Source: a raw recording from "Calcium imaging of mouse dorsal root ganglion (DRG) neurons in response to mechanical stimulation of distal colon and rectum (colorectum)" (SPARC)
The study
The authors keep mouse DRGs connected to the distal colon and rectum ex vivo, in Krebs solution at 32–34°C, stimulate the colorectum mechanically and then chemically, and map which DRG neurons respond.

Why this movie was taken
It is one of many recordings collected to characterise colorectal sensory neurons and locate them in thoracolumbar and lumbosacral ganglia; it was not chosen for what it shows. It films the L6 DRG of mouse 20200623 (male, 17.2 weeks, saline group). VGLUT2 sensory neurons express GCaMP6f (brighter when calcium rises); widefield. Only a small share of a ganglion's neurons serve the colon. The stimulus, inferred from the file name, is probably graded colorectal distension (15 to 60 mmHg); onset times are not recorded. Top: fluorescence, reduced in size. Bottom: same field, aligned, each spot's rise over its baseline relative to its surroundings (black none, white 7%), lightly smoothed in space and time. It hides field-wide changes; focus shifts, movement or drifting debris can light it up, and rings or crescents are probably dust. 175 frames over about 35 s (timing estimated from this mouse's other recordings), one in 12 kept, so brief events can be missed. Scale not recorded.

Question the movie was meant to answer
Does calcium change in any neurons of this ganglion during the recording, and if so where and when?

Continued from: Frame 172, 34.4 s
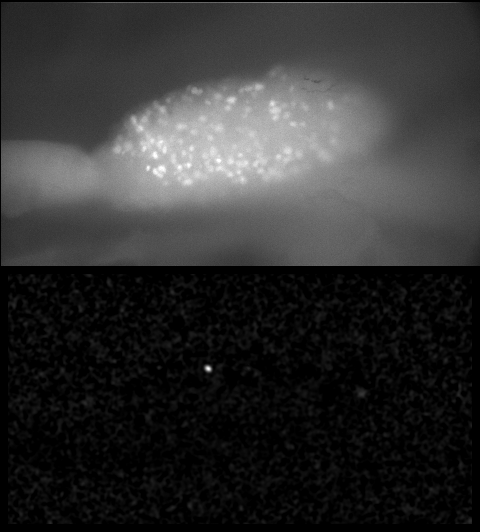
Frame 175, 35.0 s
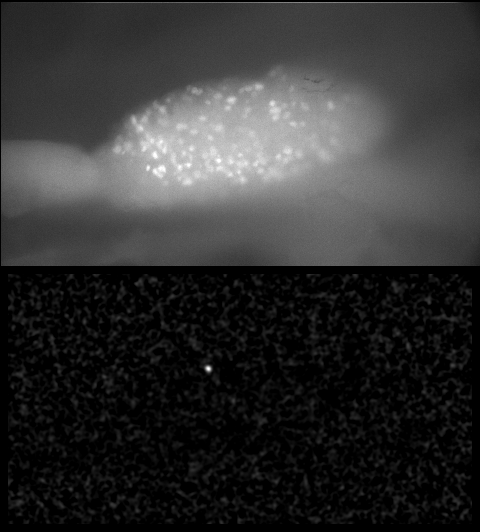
The L6 ganglion ends the recording with one neuron strongly active and no new cell recruited. The strongest mid-ganglion soma stays near the display limit to 35.0 s, so its calcium has been high for about 20 s, several seconds beyond the last shared discharge. Sustained firing in a slowly adapting or spontaneously active neuron explains this best, but calcium held high without spikes, as in a stressed cell, cannot be excluded. The soma beyond it also remains about 5% above its starting fluorescence, although it no longer stands out in the activity map, so it has not fully returned to rest.

The diffuse patch toward the far end weakens at 34.6 s and is lost by 35.0 s, without ever becoming a distinct soma, so it still reads as out-of-focus signal or slight movement. The neurons near the tapered end and the surface strands do not restart. Noise is grainier at 35.0 s, so weak firing could be missed.

Across the recording, calcium rose in a sparse, scattered set of neurons from about 5 s. Three of them shared four discharges of about 5 s, a pattern that stepped distension would produce, while others kept separate timing. Without a pressure record, neither the drive nor their colonic identity is proven.

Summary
L6 DRG somata report their axons' spikes because spikes invading the cell body admit calcium, which GCaMP6f shows as brightening. Sustained firing keeps it raised, and clearance lowers it when spikes slow. The ganglion began quiet (0 to 5 s), with only faint, movement-like signals. From 5.2 to 5.8 s four scattered neurons switched on almost together: two in mid-ganglion, one toward the far end by the surface strands and one near the tapered end.

Three of these (tapered end, surface strands and the second mid-ganglion cell) then shared four discharges, beginning near 5.5, 12, 18.3 and 24.8 s, each lasting about 4 to 5 s, with common lows near 11.5, 18 and 24.4 s and a final decline from about 29.5 s. Their calcium fell only partway in the lows. The first neuron to respond adapted within the first two discharges. Other cells kept separate timing. The strongest mid-ganglion neuron fired briefly near 8.7 s, started again near 11 s, paused at 12.9 s and stayed high from about 15 s to the end. Activity was broadest near 13.5 to 14 s.

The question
Yes: calcium changes clearly in about eight soma-sized sites and more weakly in two or three others, a small share of the visible neurons. "Where and when" are answered fairly well within the focal plane. No neuron is convincingly active at 0.0 s. Four sites stand out at 10.1 s, about eight at 13.5 to 14 s and about seven at 15.7 s. At 35.0 s only the strongest stands out, though the soma beyond it is still about 5% above its starting fluorescence. Silent somata stayed within about 1 to 2%, so movement and focus do not explain these changes. The cause is inferred: four 5 s discharges about 6.4 s apart match the four 5 s pressure steps (15 to 60 mmHg) used in this preparation [PMC6513768] and the timing seen in other ganglia of this dataset labelled as distension. A distension response is therefore very probable for the three synchronised cells. Without a pressure record, the pressure of each step and the colonic identity of every cell remain unproven.

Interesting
1. Three neurons far apart in the ganglion rise and fall together four times and then stop. In another recording of the same ganglion, also probably distension, a soma at the tapered-end cell's position discharges near 12, 18 and 24.7 s and is silent in the first period; in a mucosal-shear recording that position stays silent. This gives high confidence in a shared, externally timed drive and moderate confidence that it is distension. The tapered-end cell's calcium rises about 7% on average in the first discharge and 14 to 15% in the later three, as a stretch afferent that soon reaches its ceiling would show. A synchronised pressure trace and randomised step order would test both.

2. One neuron holds high calcium for about 20 s, ignores the gaps between discharges and outlasts them. A soma at the same position fires in irregular bursts, already under way at the start, in the shear recording, so spontaneous activity is a good candidate beside a slowly adapting afferent or a stressed cell. The elevation is secure, its cause uncertain. A long recording without stimulation, spike recording and blocking sodium channels would separate these.

3. Neurons differ in persistence: some follow each discharge, one adapts early, others join late or fire alone. These could be distinct afferent classes, different distances from the stimulus, or cells that do not serve the colon. I am confident of the diversity, not of classes. Repeated identical steps, receptive-field probing and retrograde labelling from the colon would test which patterns are reproducible and colonic.

